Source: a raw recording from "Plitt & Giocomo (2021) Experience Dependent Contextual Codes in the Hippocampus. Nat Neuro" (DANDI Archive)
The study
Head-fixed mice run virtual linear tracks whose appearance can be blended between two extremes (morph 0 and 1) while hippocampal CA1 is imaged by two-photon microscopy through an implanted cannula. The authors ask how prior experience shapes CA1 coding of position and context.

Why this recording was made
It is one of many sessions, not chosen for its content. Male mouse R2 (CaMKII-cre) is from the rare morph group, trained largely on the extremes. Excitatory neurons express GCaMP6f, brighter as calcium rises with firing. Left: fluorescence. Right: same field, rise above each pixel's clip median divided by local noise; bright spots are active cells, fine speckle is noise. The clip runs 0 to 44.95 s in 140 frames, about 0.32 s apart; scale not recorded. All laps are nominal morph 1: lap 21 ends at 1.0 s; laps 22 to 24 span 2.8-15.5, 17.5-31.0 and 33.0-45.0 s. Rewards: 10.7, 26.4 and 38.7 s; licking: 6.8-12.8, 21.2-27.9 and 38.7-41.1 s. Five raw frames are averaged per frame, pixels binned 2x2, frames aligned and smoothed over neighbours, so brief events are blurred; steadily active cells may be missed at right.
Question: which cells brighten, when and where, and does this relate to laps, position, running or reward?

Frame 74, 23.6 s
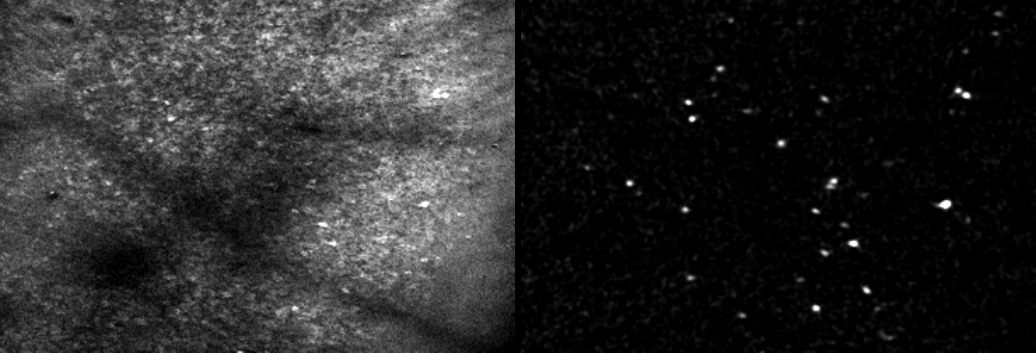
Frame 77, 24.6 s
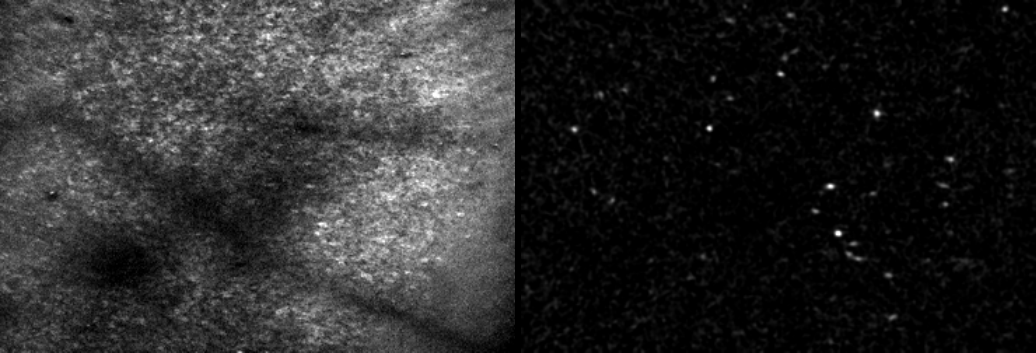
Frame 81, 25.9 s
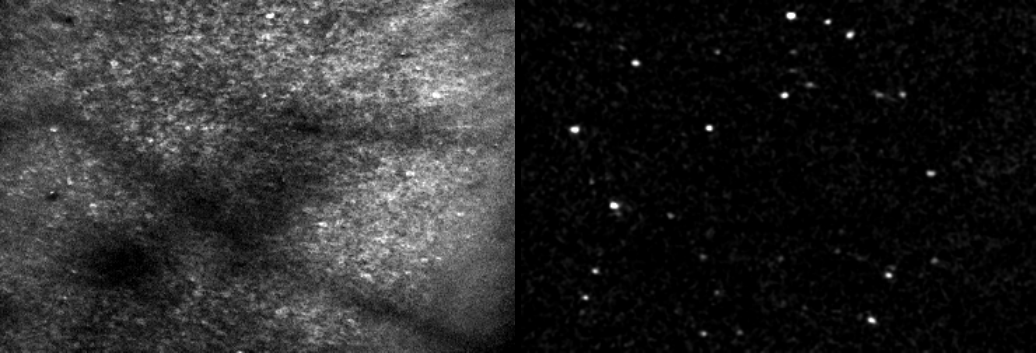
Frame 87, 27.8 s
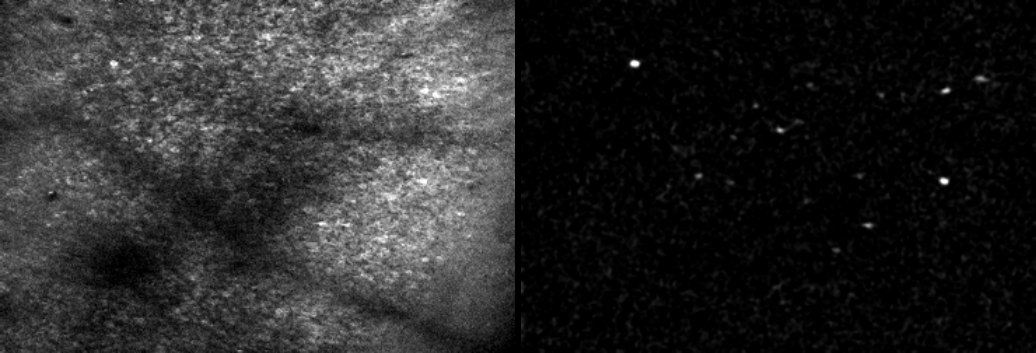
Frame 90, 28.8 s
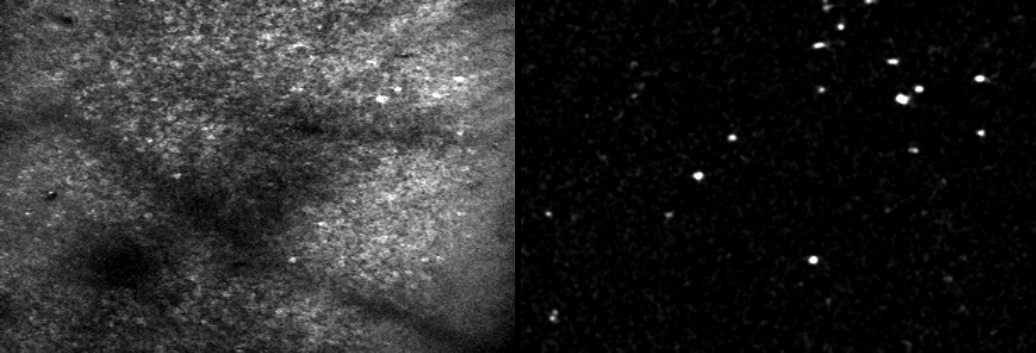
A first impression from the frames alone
The unfamiliar set recruited in lap 23 returns as a dimmer set at a similar place in lap 24. Seen: comparing the contact sheets, at least eight somata bright at 23.6 s are at the same places in the sheet at 38.5 s, just before the lap 24 reward, but weaker. They include members of close pairs. I do not find them at 8.7, 9.4 or 10.0 s, when the mouse crossed the comparable part of lap 22. The earlier notes said the map switched and then switched back, and missed this match. The two moments are about 6.1 and 5.5 s into their laps, both probably near 270-300 cm. They differ in distance to reward (2.8 s before it versus 0.2 s) and in licking (present versus absent), so position is the simplest shared factor. Inference: several cells may have gained a field together in lap 23 and kept it, rather than the map being fully restored. A strong first event with weaker later firing on the same place would suit abrupt, plateau-driven field formation (behavioural-timescale plasticity, known in CA1), but joint acquisition by many cells would be unusual. Alternatives are an existing unreliable assembly that skipped lap 22, or an assembly tied to an unmeasured state.

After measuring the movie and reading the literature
Place-tied cell group weak one lap, then returning
Near 285 cm on a virtual track, 44 spots, about 41 separate hippocampal cells, lit up on one lap; 26 of them lit again, more dimly, at about the same place on the next lap, 16 of which had been silent there on the lap before.

Whether these cells were new on lap 23 cannot be tested: no earlier lap except 22 crosses this stretch in the clip. What can be tested is the recurrence, and it is real. Forty-four spots (about 41 separate cells) brighten at 23.3-23.9 s, as the mouse crosses about 274-298 cm of lap 23. On lap 24, 26 of 44 brighten again around the stop at 287 cm; 25 do so in a narrower window where an identity shuffle averages 5.6 and never exceeds 15. Shifting traces in time never exceeds 20. The raw panel agrees, and the best match to the lap-23 pattern is the same place on lap 24. Surrounding texture does not recur with it, so movement or refocusing is unlikely. Frame averaging blurs timing but could not copy a pattern 15 s later.

The first account needs correcting. Thirteen of the 44 were active on lap 22, and only 10 of 44 were silent through all of lap 22 and then returned. Dimming is not a mark of new cells: stable cells dim equally (0.48 against 0.45).

The shared factor is best read as position: the events lie about 3 cm apart by place but about 82 and 5 cm from reward. Speed was also more alike on laps 23 and 24 (about 37 and 39 cm/s) than on 22 (29), so a state effect is not excluded. On lap 22 the population lagged, then jumped near 309 cm to a weak version of lap 23's reward-approach pattern, largely passing over this stretch.

With equal criteria, 22 cells at 250-310 cm skip only lap 22, against 2 skipping only lap 23 and 9 only lap 24. Elsewhere one-lap skips run from 0 to 16. So skipping is common and this is its largest case. Sixteen absent-then-return cells start a median 8 cm earlier on lap 24 (14 of 16), as plateau-driven formation would predict, but they do not differ significantly from stable cells (p about 0.22-0.24), and control shifts reach 23 cm either way. In another mouse, return is also poor in the reward region.

I favour unreliable expression of existing or latent fields (about 67%) over joint formation (about 20%). The source paper could not be opened. The nearest paper opened, PMC12483510, reports surges of new fields in familiar corridors over 3-10 laps with near-global remapping. Only the one-lap, one-stretch extent would be new. Plotting every lap of the deposited session would decide it.

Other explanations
1. Joint field formation in lap 23, kept in lap 24 (about 20%). For: 16 of 44 absent at this place in lap 22, present in 23 and 24; 14 of 16 start earlier in lap 24 (median 8 cm, p 0.004), as reported for BTSP-like formation. Against: the direct comparison with the 10 cells already active in lap 22 is not significant (p 0.22-0.24 at four onset levels) and the shift weakens to p 0.051 at the 0.7 level. Control onset shifts elsewhere run from -23 to +23 cm. Only 10 of 44 are silent for all of lap 22 and return. Dimming equals stable cells, the set was selected at its brightest, and laps before 22 are unseen.
2. State or speed assembly not tied to place (about 10%). For: 270-290 cm was crossed at about 37 and 39 cm/s in laps 23 and 24 but 29 in lap 22 (interpolated). Against: the set does not rise at similar speeds elsewhere in the clip (trace); licking and distance to reward differ between the two events.
3. Focus or motion artefact (about 3%). Against: residual texture outside spots at 23.6 and 38.5 s correlates 0.019 (null median -0.02, 95th percentile 0.05), while 9 s and 23.6 s correlate 0.146, above the null 99th percentile. Depth changes within a frame's average were not measured.
4. Chance or display noise: excluded by shuffles and the left panel.
5. Reward-relative firing: disfavoured for this set (82 cm against about 5 cm to reward), though the later weak match of laps 22 and 23 does follow reward or stopping.

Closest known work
PMC12483510 (opened, passages read): CA1 imaging in familiar virtual corridors. Same: new fields appear suddenly in familiar laps; some sessions show formation 'surges'; BTSP-like formation has a larger first event and a backward shift; reversible switches of representation are shown. Differs: surges last 3-10 laps and accompany an essentially global switch (5.4% of cells keep their tuning). Left as new here: only the one-lap, one-stretch extent, with much of the map before it kept. It mentions Rolotti et al. 2022, that lateral inhibition limits simultaneous induction (seen only as cited there).
PMC12229899 (opened, passages read): CA1 with moving hidden rewards; reward-relative and track-relative cells. Differs: defined across reward-switch blocks, and this set is not reward-relative.
PMC8137926 (not opened; search summary): fields emerge rapidly and shift backwards in new environments; here the track is presumably familiar from training.
PMC9636178 (not opened): loss of reward expectation lowers place-field reliability; here reward continues.
PMC10706252 (not opened): fields vanish, remap or persist across epochs of experience.

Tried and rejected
Backward onset shift as evidence for plasticity: not relied on, since new against stable cells gives p 0.22-0.24. Centre-of-mass shift of -17 cm: not relied on, because lap 24 is capped by the stop at 287 cm. Preserved firing order: not shown (rho 0.25, p 0.22, 26 cells). Dimming as a plasticity mark: rejected (0.45 against 0.48). Focus or shift artefact: not supported. Whole-map switch and return: not supported before about 280 cm. Selecting from the lap-24 side: 10 of 17 cells silent in lap 22 are also active in lap 23, against 18 of 33 the other way; in the union of 42, 31 are brighter in lap 23.
Processing: averaging five frames and smoothing over neighbours blur timing by a frame or more but cannot copy a pattern 15 s later. The median subtraction and 45-s excerpt can hide steady cells and all earlier laps, so 'new' could be produced by the excerpt. Clipping at 255 distorts the right-panel ratio, hence the left-panel ratio.

